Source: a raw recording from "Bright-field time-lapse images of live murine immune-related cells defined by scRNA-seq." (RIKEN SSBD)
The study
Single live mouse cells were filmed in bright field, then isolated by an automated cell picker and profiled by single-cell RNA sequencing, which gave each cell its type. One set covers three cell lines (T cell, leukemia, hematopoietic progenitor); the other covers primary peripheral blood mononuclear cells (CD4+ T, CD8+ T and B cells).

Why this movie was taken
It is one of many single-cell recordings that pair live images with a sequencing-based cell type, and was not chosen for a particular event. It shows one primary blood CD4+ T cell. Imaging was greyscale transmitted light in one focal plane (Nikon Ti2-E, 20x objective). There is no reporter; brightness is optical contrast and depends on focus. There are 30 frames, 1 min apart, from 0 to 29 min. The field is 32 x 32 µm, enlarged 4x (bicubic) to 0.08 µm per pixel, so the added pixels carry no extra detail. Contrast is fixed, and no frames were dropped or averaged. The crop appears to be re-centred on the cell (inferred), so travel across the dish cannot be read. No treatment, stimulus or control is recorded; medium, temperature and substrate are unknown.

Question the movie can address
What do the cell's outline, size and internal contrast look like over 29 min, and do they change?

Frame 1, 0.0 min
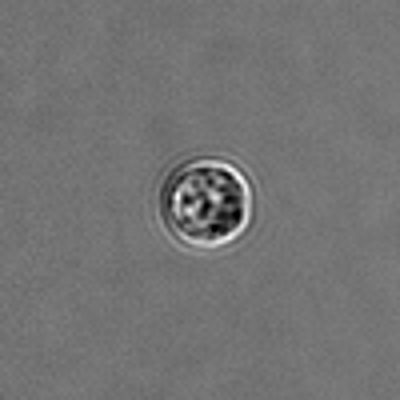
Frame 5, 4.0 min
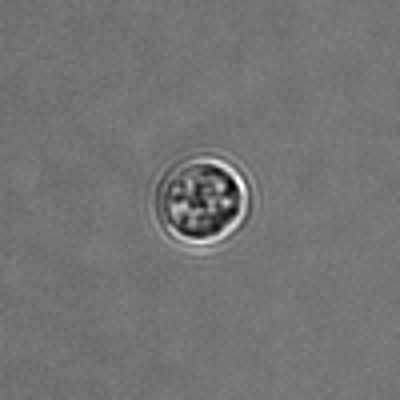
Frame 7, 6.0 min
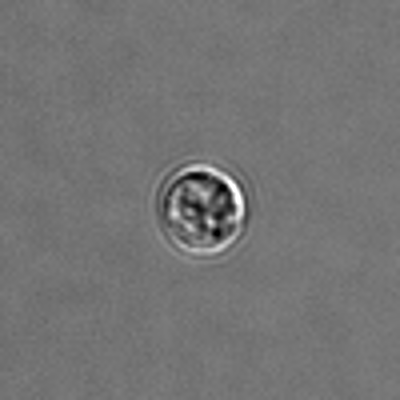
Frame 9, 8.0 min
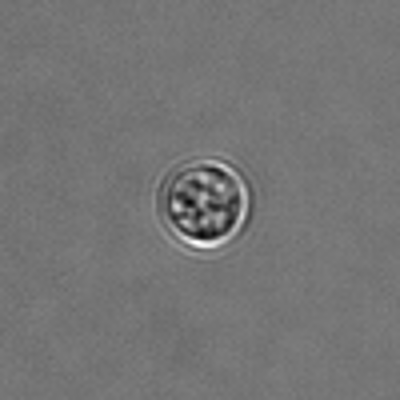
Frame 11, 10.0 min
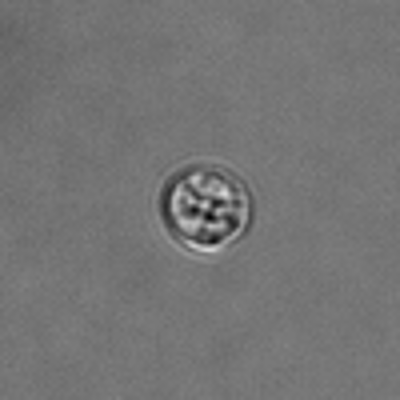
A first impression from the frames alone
The pale, cell-sized companion may have been stacked on the T cell from the start. Frames: at 0-8 min the cell has a strong bright rim on one side and a dark or faint extra margin on the other. The last frame, taken just after a second circle slid into line with the cell, looks much the same: bright rim, thick dark inner band and a faint leftover margin. From 20-24 min the upper edge is dark, sometimes doubled, and the bright arc sits below; at 25 min the pale circle emerges on the lower side. Inference: two nearly concentric bodies with a slowly changing offset could explain the lopsided rim, the brief flat sides and the lack of any visible approach at 24 min. Relative sliding could also add to the changing interior. The notes treat the early rim as ordinary optics of a lone cell, which remains the simpler reading.

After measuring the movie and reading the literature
Whether the second cell hid there stays open
In the 25 pictures before a pale second body appears beside this T cell, none shows it clearly off to one side, but these pictures cannot rule out that it was hidden almost exactly in line with the cell.

The tests that would settle this could not be run: there is no focal stack, no membrane dye, and no clearly isolated cell from the same plate. What follows concerns one T cell in one movie.

For 25 minutes a mouse CD4+ T cell appears alone. A smooth, pale circle of nearly its size then overlaps its lower right side and by the last frame lies almost in line with it. Was it there all along, explaining the one-sided rim?

The one-sided rim is real. Its bright side turns from right to bottom and its mean brightness falls. In the first seven frames it is unusually one-sided: that level is reached in only 7 of 150 frames from five other movies, 5 of them from the same plate. The last frame resembles four of the first seven, but single frames of other cells resemble it equally well.

I fitted one ring and then added a second with the companion's profile. In 0 of 25 early frames did the second ring lie 2 um or more off-centre, against 4 of 5 once the companion is visible and 1 of 150 in other movies. When the companion's profile was added artificially to frames 8-24, it was recovered in 89-100% of cases at 1 um or more. At 0.5 um recovery was 22%, and at half contrast 33-78%. So a clear, displaced companion is unlikely in those frames; a centred or faint one is not excluded. The improvement in fit is itself no evidence, since 43 of 150 control frames improve by 20% or more.

Two observations favour a later arrival. From 24 to 25 min the bright lower arc and dark upper margin persist although the companion stands 3.6 um away, so the late lopsidedness does not need it. The early bright side lies elsewhere and is not covered by this. And the companion, once seen, sits 2.3-3.9 um away in four successive frames, with no smooth lead-in.

Other results go the other way. A T-cell profile plus a centred companion fits the first seven frames as well as the last, though it fits other cells too. A B-cell movie from the same plate shows an offset crescent that later becomes a plain ring.

The projection could produce the ambiguity: one focal plane superposes bodies at different heights. Averaging and enlargement did not create it. The companion's identity and the cause of the changing rim are untested. No source paper was found; the nearest opened paper notes that bright-field borders are hard to place when cells clump. I favour near-focus optics of a lone cell and put a stack lasting from the start at about 20%.

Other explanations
1) Companion within about 0.5-1 um of centre, or faint, throughout. For: mostly undetectable; early rim level, image energy and template fit resemble frame 30; plate3_35 shows an offset crescent becoming a plain ring. Against: 0 of 25 frames at 2 um or more, then 4 of the next 4 at 2.3-3.9 um; no smooth lead-in; rim level and template fit are low in many of frames 8-20. About 20%.
2) Companion in line only in about frames 1-9, gone, then it or another returned. For: the template fit is good in frames 1-7 and 9 and poor in many of frames 8-20. Against: same fit works on control cells; frames 26-30 with a companion are less lopsided (10-22%) than frames 1-7 (23-45%); early arc peaks 100-135 exceed 65-96 in frames 26-30. About 10%.
3) Fixed illumination tilt alone. Against: bright side turns about 80 deg.
4) Companion is a bleb of the T cell. Against: near full circle of cell size within 1 min; not formally tested.
5) No visible approach means hidden before. Weak: 1-min sampling, re-centred crop, vertical arrival (inference).

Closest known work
Nearest opened: PMC2760782 (passages): bright-field focus stacks of macrophages; says borders are often impossible to locate by eye when cells clump. Same: ambiguous bright-field borders. Differs: adherent macrophages, no stacked pair.
PMC13622468 (passages): imaging cytometry separating real immune doublets from coincident events in human PBMC. Same: apparent pairs may be chance. Differs: flow, human, multi-colour.
Not opened, abstracts only: PMC13581057 (incomplete red-cell lysis in mouse blood), PMC8668327 (overlapping red cells hard to segment).
Left as new: nothing established; only the unproven possibility of a hidden, centred partner in this one movie.

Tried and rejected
Integrated contrast as an absorption sign: too noisy (frames 1-25 mean -138, SD 74; frames 26-30 mean -108; corner null SD 117). Outer-fringe circularity: 0.15-0.34 um residual before and 0.14-0.31 after, so it misses even the visible companion. Area mask: 8.3-8.9 um before, 9.2-10.4 um after; flags the visible companion, blind to a centred one. Rim correlation, fit gain and fixed-template sum: not specific. Image energy: about 290-355 in frames 1-7, mostly 230-310 in 8-25, 271-351 in 26-30; favours the stack but also follows focus. Processing: no repeated frames, negligible saturation; no averaging, and 4x enlargement cannot add a ring. Projection matters: one plane superposes bodies at different heights, and re-centring hides travel. Injection output of a check was cut off; redone in a check. My first draft used fit gain as evidence; withdrawn.

